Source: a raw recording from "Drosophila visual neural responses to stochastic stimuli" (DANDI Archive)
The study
The authors manipulate ion channel expression in single cell types of the fruit fly motion-detection circuit and ask how the timing of excitatory and inhibitory inputs sets the speed tuning of the direction-selective cells T4 (light edges) and T5 (dark edges). T4 receives excitation from Mi1 and Tm3 and inhibition from Mi4 and CT1.

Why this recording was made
It is one of many from flies of different genotypes, not chosen for what it shows, and may be uneventful. This living female carries RNAi against the potassium channel slowpoke in Mi1. The imaged cells are T4 and T5 in the optic lobe, with GCaMP6f (brighter when calcium rises), by two-photon microscopy at 930 nm. Left: fluorescence at fixed contrast. Right: dF/F against each pixel's 25th percentile in the clip, black -37.0% to white +555.8%. The clip is the first 780 of 12762 raw frames, 4 averaged per frame: 195 frames, about 0.31 s apart, 0 to 59.69 s, assuming 13 Hz (the series header says 3 Hz, taken to be an error). Visual stimuli were used in the session, but what was shown and when is not stored. Scale is not recorded. Stored frames appear motion-corrected, so black margins and jumps can occur; stripes or uniform flicker are probably stray stimulus light. Smoothing is 1 px; bleaching is uncorrected.

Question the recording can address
Where and when, if at all, does calcium change in T4 and T5 neurons of this fly during the clip?

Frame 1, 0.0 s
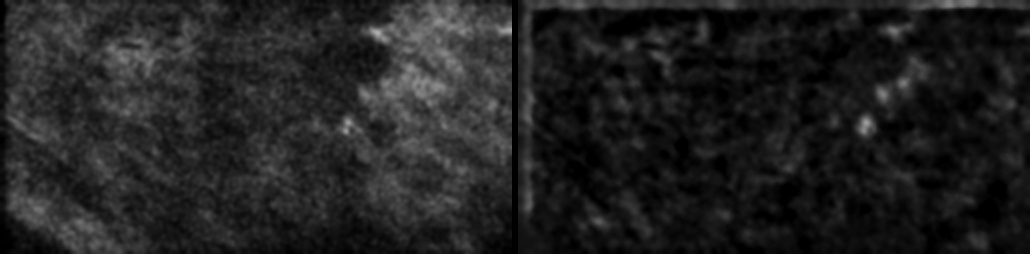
T4 and T5 neurons report the direction of moving edges, and here GCaMP6f reports the calcium inside them. T4 dendrites lie in medulla layer 10 and T5 dendrites in lobula layer 1, and both send axons to the lobula plate, where four layers each collect one preferred direction (PMC6338461, PMC5047565). T4 compares excitation from Mi1 and Tm3 with spatially offset inhibition from Mi4 and CT1, so the relative timing of these inputs sets the speed it prefers. Slowpoke is a calcium-activated potassium channel that helps repolarise neurons. Knocking it down in Mi1 should alter how quickly Mi1 signals decay and so shift T4 tuning, while T5, which draws on Tm1, Tm2, Tm4 and Tm9 instead, should be less affected.

At the start most of the labelled neuropil is quiet, with dF/F near baseline, including the closely viewed patch. A short row of small spots along the border of the brightest neuropil, next to a dark, unlabelled gap, has raised dF/F. These could be neurites or terminals with raised calcium, but the baseline is taken from the whole clip, so a structure now lying at a different place or depth would look the same. The resting fluorescence is diffuse, as expected from many fine, overlapping processes, so I cannot separate T4 from T5 or assign layers. Whether a stimulus is on is unknown.

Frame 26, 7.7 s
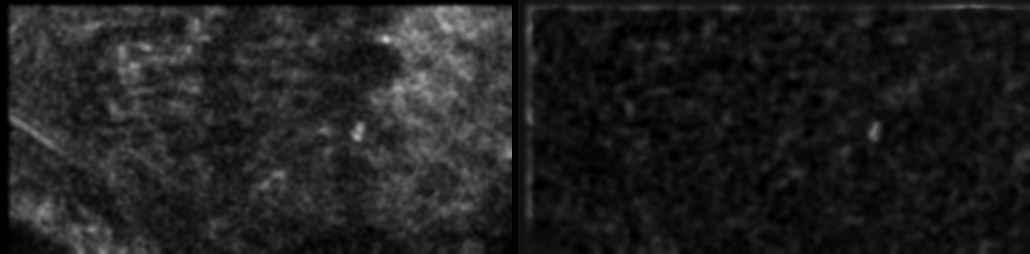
The T4 and T5 neurons show no convincing calcium response over these 7.7 s. The broad neuropil stays near baseline, and its mottled texture in the closely viewed patch changes without any steady brightening, as expected if these cells are not strongly driven together. The uniform background also stays low and flat, so if it carries stray light from the display, nothing bright is sweeping past the eye yet. Brief or sparse signals in single fine processes could still be lost in the noise.

The row of spots along the neuropil border fades only gradually: its second spot is still present at 2.5 s, is weaker by 4.6 s and faint by 7.7 s, while one compact spot persists. Meanwhile the tissue settles slowly sideways and the fine processes become crisper, which fits a slow change in position and depth. A slow fade in step with that settling is better explained by bright neuropil moving off the gap border than by calcium leaving these neurites. The persistent spot moves with the tissue and is probably a bright neurite or terminal. Nothing here yet tests the Mi1 slowpoke knockdown.

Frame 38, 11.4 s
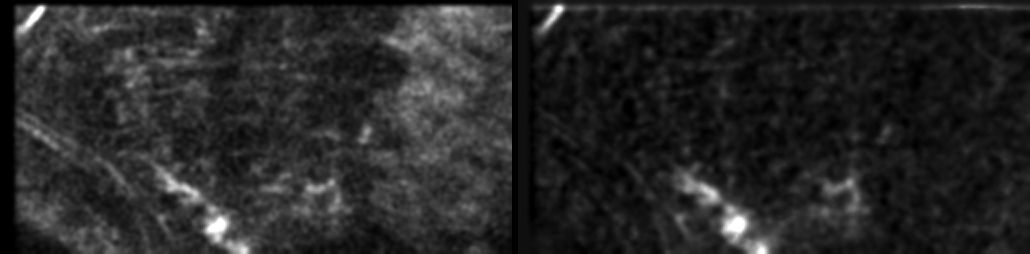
T4 or T5 neurites become active in two steps. First, at about 8.6 to 9.5 s, the band of labelled neuropil across the fibre tract brightens by about a quarter, together with fibres in the far corner and a faint forked process beside the tract. The background rises at the same time even in the dark, unlabelled gap, which is probably stray light from a brightening display. Light increments drive T4 rather than T5, so this band may hold T4 dendrites in the medulla, though its identity is a guess.

Then neurites at the edge of the imaged region, near the end of the tract, take up calcium strongly. A faint glow at 10.2 s becomes saturated spots by 10.8 to 11.1 s and extends along the tract by 11.4 s, when a smaller branched patch lights deeper inside. These spots appear before most of the sideways tissue shift, which builds gradually from 11.1 s, so movement did not start the event. A focus change could still contribute, because the tract strands also separate. The straight corner fibre is already very bright at 11.1 s. The broad neuropil stays near baseline, so only a limited set of processes takes part.

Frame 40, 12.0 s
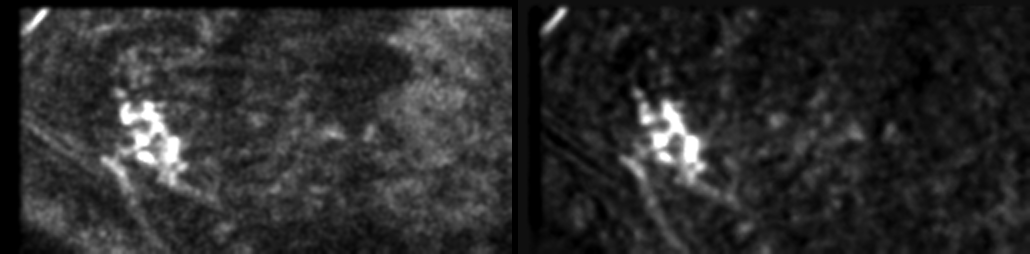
A patch of calcium activity now seems to travel through the T4 and T5 neurites beside the fibre tract. At 11.4 s the brightest spots lie at the edge of the imaged region. By 11.7 s these have dimmed and a compact cluster glows further along the tract, and by 12.0 s the brightest zone has advanced again into a lattice of branches and swellings, probably dendrites or terminals. The fainter, deeper patch shifts in much the same direction. T4 and T5 arrays are retinotopic, so a moving edge could produce such parallel waves by driving neighbouring columns in turn, though no stimulus record confirms this.

The dark gap, compact spot and corner fibre barely move meanwhile, so my earlier focus-shift explanation now looks weaker. It is not excluded, because a fibre beside the tract also sharpens, which could be focus or calcium in an axon. Cell type and any effect of slowpoke knockdown remain unresolved.

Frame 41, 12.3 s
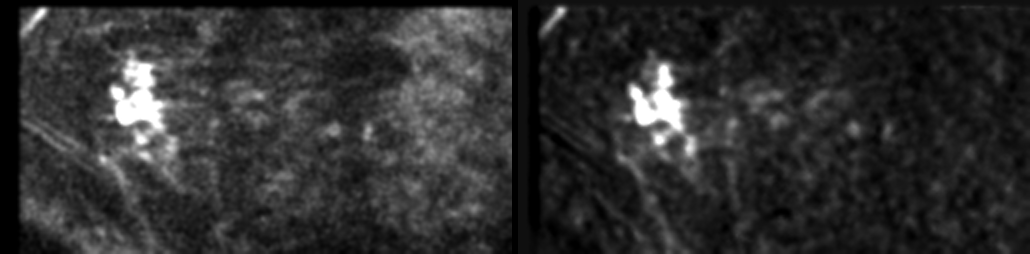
The calcium activity advances again, leaving the T4 and T5 neurites that lit up first and moving into their neighbours farther from the fibre tract. The individual swellings hold their positions while their brightness changes. Those nearest the tract dim sharply, those in the middle merge into one very bright mass, and a previously faint group beyond them switches on. Tissue drift would carry all the swellings together, so this favours calcium rising and falling in successive processes, although a small focus change could still contribute.

Dimming within about 0.3 s is plausible for GCaMP6f once calcium influx stops. The fibre beside the tract fades along with the nearest swellings, which fits a calcium transient in an axon of the early-active cells better than the sharpening focus I considered before. A fainter patch deeper in the neuropil also brightens, perhaps other compartments of the same cells. Sequential drive by a moving edge remains the likeliest cause, but it is unconfirmed. The surrounding neuropil stays near baseline.

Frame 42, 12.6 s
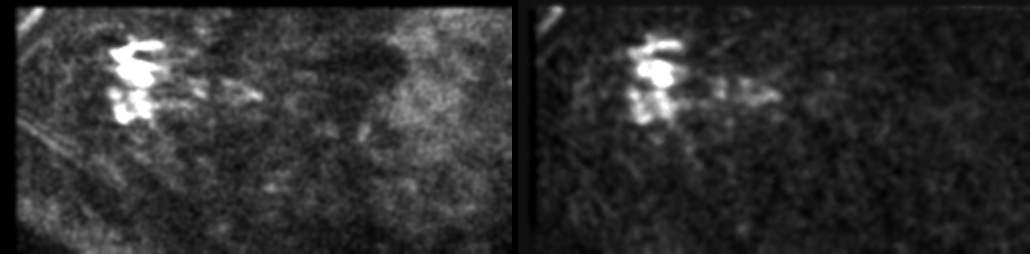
The calcium activity advances again, switching on T4 or T5 neurites still farther from the fibre tract while those behind them decay. A new elongated process lights up at the leading side, a dense core stays very bright, and the trailing swellings drop to intermediate dF/F; those nearest the tract have returned close to baseline. This bright front with a fading tail is what sequentially driven neighbours should produce, because GCaMP6f fluorescence outlasts calcium entry.

The compact spot and corner fibre shift only slightly, and not in the direction the activity travels, so drift cannot carry it. The swellings no longer match one to one with those before, however, so a small depth change may be reshaping them. The fibre beside the tract has also vanished, by calcium decay or loss of focus.

The deeper patch becomes more compact and joins the trailing group through faint processes, possibly other compartments of the same cells. The broad neuropil remains quiet.

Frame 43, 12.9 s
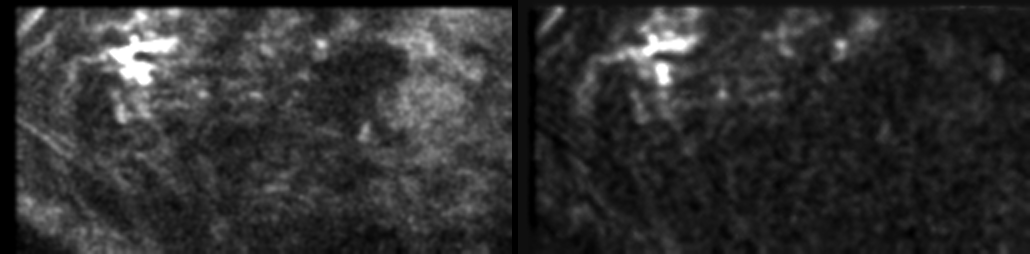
The calcium front moves on once more: the leading T4 or T5 process stays saturated and gains side branches, while the dense core behind it shrinks to one short segment and the two trailing limbs fade. The limbs and the leading process stay nearly in place as their brightness changes, again favouring decay and recruitment of separate neurites over sideways drift. A curved neurite running from the leading process toward the tract also brightens, perhaps an axon or connecting branch of the newly active cells.

The deeper patch does not simply fade: its activity has moved on to small spots near the dark gap, level with the main front. The two patches have kept pace since 11.4 s, as two parts of a retinotopic array, or two compartments of the same cells, would when one edge crosses the eye. Calcium also rises locally inside the bright neuropil beyond the gap, where an elongated process brightens by about 70%, and this probably explains why that border seems to change shape. The resting pattern of that neuropil is otherwise preserved, so depth has changed little. Most of the neuropil remains near baseline.

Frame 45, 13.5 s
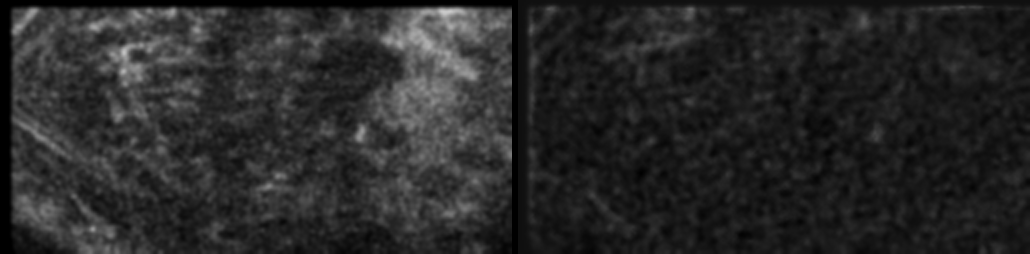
The active T4 or T5 neurites now return almost to baseline, ending the travelling episode. The trailing limbs and short dense segment fade first, while the leading process and a cluster of spots beyond it, at the edge of the imaged region, stay moderately bright at 13.2 s before they too fade by 13.5 s. This order fits a calcium front that passed through and probably left the field, followed by decay once drive ended. The curved neurite dims with the leading process, so it may belong to the same cells, and the spots near the dark gap fade in the same period.

A typical neurite keeps about 60% of its peak rise after 0.3 s and 20% after 0.6 s. That is close to the half-time of about 0.3 s for GCaMP6f implied by work on mouse dendrites (PMC5138832), so calcium clearance alone can explain the drop. A faint outline of the branches remains in raw fluorescence, so the neurites have not left the focal plane. In the bright neuropil the elongated process is still about a third above its resting level. One decay cannot reveal any slowpoke effect.

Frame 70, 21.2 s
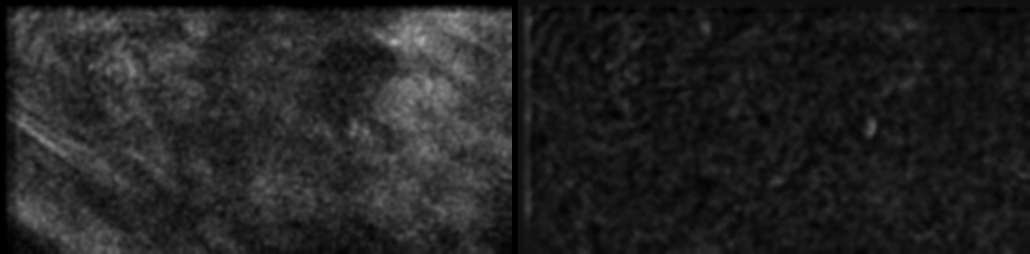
The T4 and T5 neurons stay quiet for these 7.7 s: no second wave follows, and dF/F remains near baseline in both the broad neuropil and the neurites that lit up earlier. The elongated process in the bright neuropil loses its remaining calcium signal slowly, by about 16 s.

The quiet is informative because the uniform background stays raised until about 20 s, in the unlabelled gap as much as in neuropil. If this is light from the display, the screen now stays bright, and a steadily lit screen does not excite direction-selective cells, which need moving edges. The earlier episode fell as that background was rising, which suits a light edge and therefore T4, although the stimulus is not recorded.

The compact spot rises in dF/F at 14.8 s and again at about 21 s, but the tissue shifts both times and the spot is near baseline from 16.0 to 17.2 s, so movement explains it better than calcium entry. At 21.2 s the pattern of the quiet neuropil briefly degrades, as in a real position or depth change, yet no saturated swellings appear. This weakens the idea that the travelling episode was only a depth excursion.

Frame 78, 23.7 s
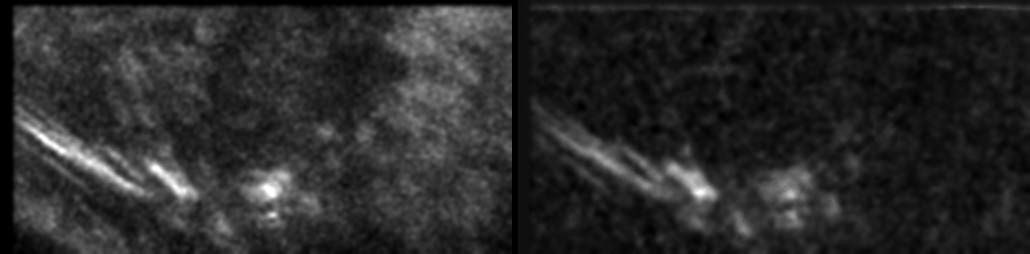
A second episode begins: after staying quiet to 22.8 s, T4 or T5 processes light up from 23.1 s at the edge of the imaged region near the end of the fibre tract, where the first episode also began. They are followed at 23.4 s by strands of the tract, probably axons, and by nearby swellings. Two of these swellings sit where faint spots were already visible at 22.5 s, so they were at least partly in focus beforehand. By 23.7 s the brightest signals lie farther in, in a thick segment at the end of the tract and a merged cluster deeper inside, so the activity is already travelling inward from that edge.

The uniform background has been falling since about 20 s, opposite to the first episode. If this is stray light from a darkening display, a dark edge is passing and T5 is the likelier responder. The tract strands rise by about 80%, whereas they barely changed in the first episode, so different axons may carry this response. Fine texture blurs and the compact spot is lost at 23.7 s, so focus contributes briefly. The broad neuropil remains near baseline.

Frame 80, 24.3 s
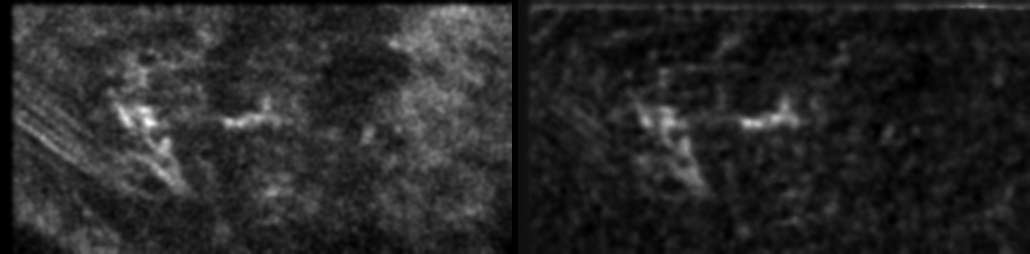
The second episode now travels too: the T4 or T5 signal leaves the fibre tract and passes into branched neurites farther from it, much as in the first episode. The tract strands, probably axons, dim first, by 24.0 s, as the thick segment at their end opens into a bright branched loop. By 24.3 s that loop has faded in place, brightness has moved to swellings beyond it, and a separate elongated process has lit up deeper in the neuropil, while the cluster below it is almost back to baseline.

The strands and loop remain visible in raw fluorescence as they dim, which fits falling calcium. A similar order in both episodes could reflect an edge moving the same way and recruiting neighbouring columns. The cluster breaks into parallel bands and fine streaks cross quiet tissue at 24.0 s, signs of movement during scanning. However, the bright neuropil beyond the gap keeps its resting pattern and the tissue shift is much smaller than the distance the front covers. A focal plane sweeping through slanted fibres is therefore the weaker explanation, though not excluded.

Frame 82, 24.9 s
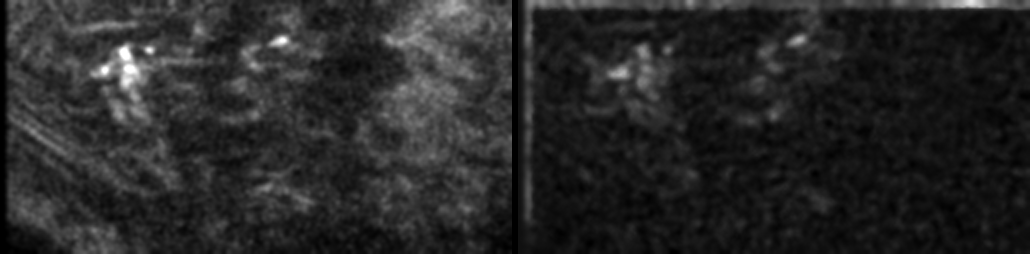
The active T4 or T5 neurites keep handing the signal on to neighbours farther from the fibre tract, in the same direction as the first episode. By 24.6 s the loop nearest the tract is almost dark, a pair of swellings beyond it stays bright, and a new group lights up farther on. By 24.9 s that pair has dimmed nearly in place, and the brightest signal has moved to the far end of the group and to small side spots, perhaps fine branches or boutons.

The deeper process fades in step, also in place, while new spots appear beyond it in the same direction. Two separated patches advancing together is what a moving edge crossing a retinotopic array should produce, and the main front covers the field about as fast as in the first episode. A curved neurite toward the tract brightens at 24.6 s much where one did at 12.9 s, so it may again be an axon or branch of these cells. The compact spot is lost and fine streaks appear in quiet tissue by 24.9 s, so some movement occurs, but the quiet neuropil keeps its pattern. The broad neuropil remains near baseline.

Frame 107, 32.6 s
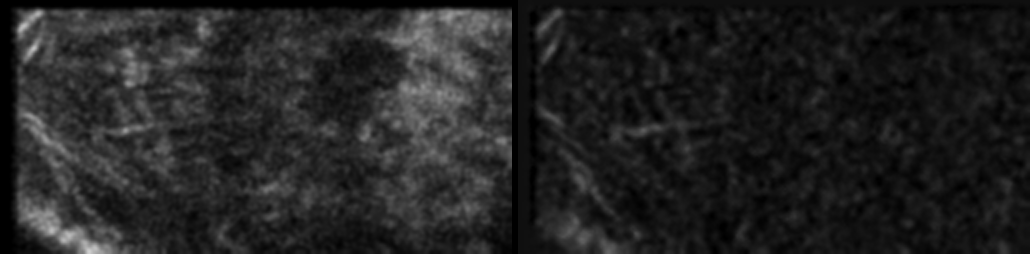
The second calcium episode ends: by 26.2 s the active T4 or T5 neurites have fallen to near baseline, and no further wave is evident in the frames up to 31.4 s. The last group to light up keeps its place and rough branched outline in raw fluorescence throughout, only much dimmer. Neurites that stay in view at resting brightness are better explained by calcium that rose and was cleared than by structures passing through focus, so this strengthens the calcium reading for both episodes. The uniform background reaches its low level by about 25.6 s and stays there, as a dark, static display would leave it, and the cells are silent.

The compact spot comes and goes beside the dark gap, following small shifts, and is not secure activity. From 32.3 s the band of neuropil across the tract brightens, and by 32.6 s corner fibres, strands and a thin, straight process join it. These are much the same places that brightened at about 9 s, before the first episode. The tissue shifts a little at 32.6 s, but the quiet neuropil keeps its pattern, so a new calcium response, perhaps in T4 dendrites, is likelier than movement in depth. The formerly active swellings are not yet bright.

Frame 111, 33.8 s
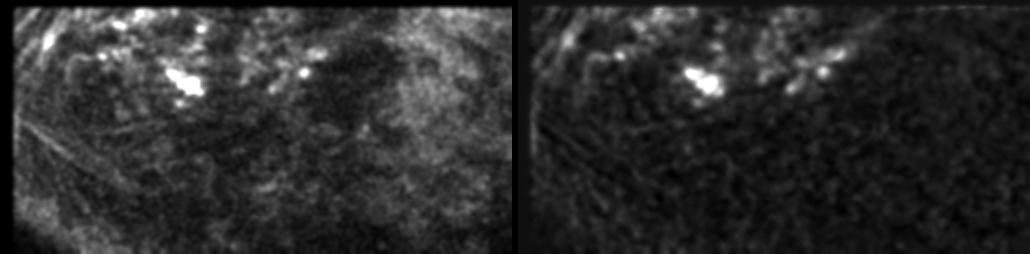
A third calcium episode begins, again in two steps. The band of neuropil across the fibre tract peaks between 32.6 and 33.2 s, about 70% above rest, with the corner fibres, while the uniform background climbs as it did before the first episode. If this is light from the display, a light edge is again passing and T4 should respond. Then T4 or T5 neurites near the dark gap and the edge of the imaged region opposite the earlier starting edge light up. Faint patches rise at 33.2 s, become discrete bright swellings by 33.5 s, and by 33.8 s the strongest signal is a saturated cluster farther inside the neuropil. Dim swellings already lay near that spot at 33.5 s, so calcium entry into processes already in view is plausible.

The signal spreads inward from that edge, toward the tract, whereas the earlier episodes travelled away from it. An edge moving the opposite way, driving differently tuned cells, would explain this, though two steps are few. A local rise of about half appears in the bright neuropil beyond the gap at 33.8 s; the rest of it stays near baseline. Its resting pattern is unchanged, so depth has moved little.

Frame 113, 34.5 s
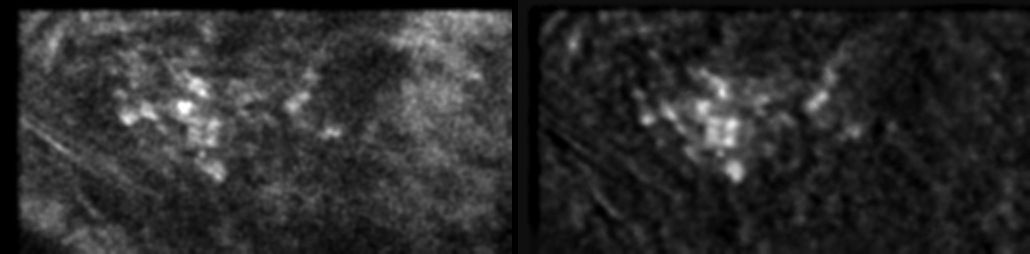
The third episode now passes deeper into the neuropil, as T4 or T5 neurites near the edge of the imaged region quieten and others farther inside become active. The outer swellings dim by 34.2 s, while the saturated cluster persists and a second band brightens beside it. By 34.5 s that cluster has fallen to a thin segment of intermediate dF/F at nearly the same place, and separate swellings beyond it and to one side have switched on. The patch beside the dark gap advances with it.

Decay in place with recruitment ahead fits calcium moving through successive processes, perhaps neighbouring columns driven by a moving edge. Over three steps both patches have travelled toward the tract end, opposite to the first two episodes. Different subtypes prefer opposite directions, so this could be a second T4 population answering an edge that moves the other way, although layers cannot be identified here. The parallel bands and a sideways shift show some tissue movement, but the shift is far smaller than the distance travelled and the resting pattern of the quiet neuropil persists. Most of the broad neuropil stays near baseline.

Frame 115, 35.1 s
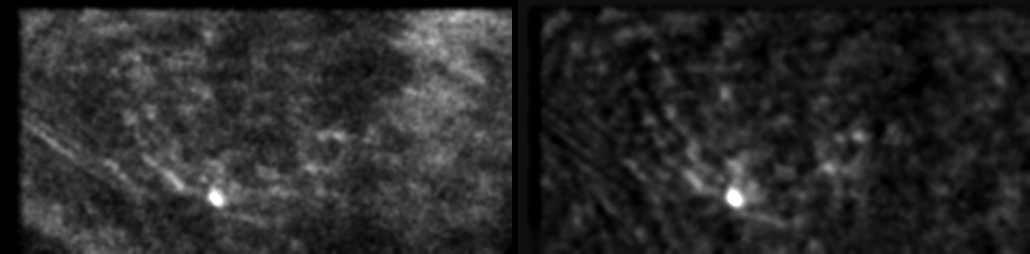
The calcium episode narrows as it moves deeper: T4 or T5 neurites that were active at 34.5 s fall quiet, and activity ends up in one small swelling ahead of them. By 34.8 s the broad cluster has faded, the swelling at its leading side has risen from intermediate to saturated dF/F, and a new saturated swelling has appeared beyond it. By 35.1 s the first is dim again while the second stays saturated. Both keep their positions as they switch, which favours calcium rising and falling in separate processes over sideways drift.

The second patch, near the dark gap, advances the same way: its oblique segment fades, a swelling beyond it peaks at 34.8 s, then only faint spots remain. Parallel steps in two patches fit an edge crossing retinotopic columns. The front covers the field about as fast as in the first two episodes, only in the opposite direction, which suits a display-driven edge. Across this episode typical neurites lose about half their signal in 0.3 s, which GCaMP6f can follow. The tissue reaches its largest sideways shift here, so movement may sharpen the strands nearby. The broad neuropil stays near baseline.

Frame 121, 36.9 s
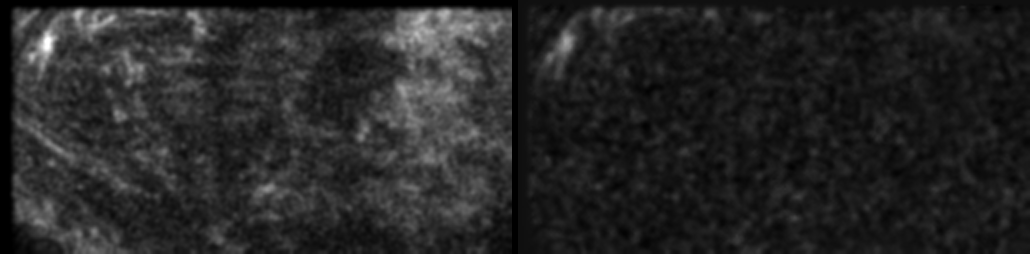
The third calcium episode ends as its front reaches the edge of the imaged region near the tract end, where the first two episodes began. By 35.4 s the saturated swelling has fallen to modest dF/F, and by 35.7 s it is near baseline while a fresh patch of T4 or T5 neurite brightens ahead of it, at that edge. This patch fades mostly by 36.3 s. The order matches one more recruitment step followed by decay once drive moved on. The swelling and its branches dim together in place at 35.4 s, at a rate within reach of GCaMP6f, which fits calcium clearance. The second patch near the dark gap also fades. The uniform background stays raised, as it did after the first episode.

At 36.9 s processes in the far corner, on the other side of the fibre tract, and along the adjoining edge brighten after a faint glow at 36.6 s. A small area of the bright neuropil beyond the gap rises at the same time, by about 40%. Calcium entry in a few cells is plausible, but these sites lie at the margins and I cannot yet exclude movement. Most of the broad neuropil stays quiet.

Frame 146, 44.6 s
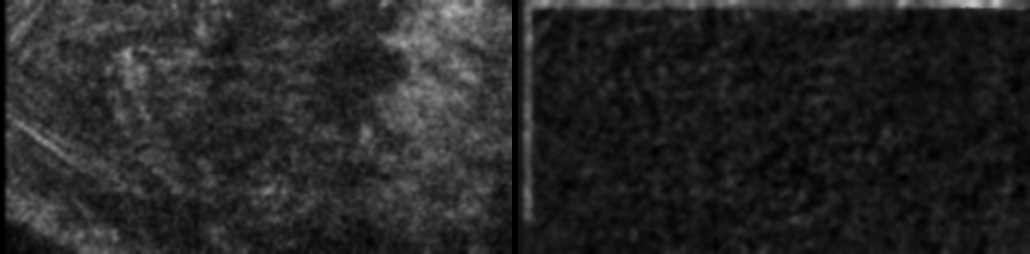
The event that began at 36.6 s stays local and ends within about 3 s, after which the T4 and T5 neurons are quiet. By 38.2 s the bright corner process has dimmed but keeps its elongated shape, while a compact spot farther along the adjoining edge is brighter. A small area of the bright neuropil beyond the dark gap rises with them, peaks about 70% above rest at 38.2 s and returns by about 40 s, so that neuropil is not wholly unresponsive. By 39.4 s the corner and edge processes are near baseline.

This response is slower than the travelling episodes and no front crosses the field, so a passing edge over these columns is a poor explanation. A few cells or branches with other tuning could be active, but the texture of the quiet neuropil is least stable in just these seconds, so movement may exaggerate it. Straight corner fibres return by 44.6 s without comparable dF/F, so tissue movement does not always mimic an episode.

The uniform background stays raised until about 44 s with the cells silent, again as expected if the display is lit but still. The bright strips growing along the borders are motion-correction margins, not calcium.

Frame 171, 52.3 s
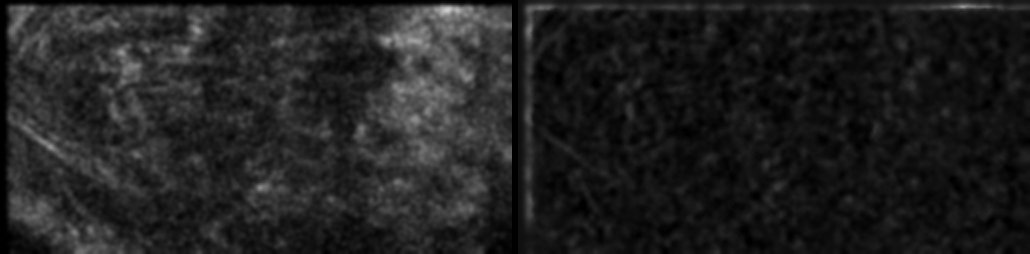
A fourth travelling episode crosses the T4 and T5 neurites, weaker than the third but in the same direction, toward the tract end. Spots and an angled process light at the imaged edge at 45.8 s, branched neurites farther in follow at 46.2 to 46.5 s, and two adjoining swellings near the end of the tract become very bright at 46.8 to 47.1 s. At 47.4 s these dim while the tract strands, probably axons, brighten by about half and a stack of swellings lights up deeper in the neuropil. The strands fade by about 48 s, whereas the deeper patch fades slowly and lingers faintly to about 50 s.

The uniform background falls between about 44 and 49 s, as it did around the second episode. If this is a darkening display, both are responses to a dark edge, and T5 is the likelier source. The strands brightened strongly in just these two episodes, so they may be T5 axons, although nothing here identifies them. The neuropil across the tract, which rose with the brightening background, stays at rest. The tissue shifts a little at 47.1 s, but the quiet neuropil keeps its pattern. By 52.3 s the neurons are quiet.

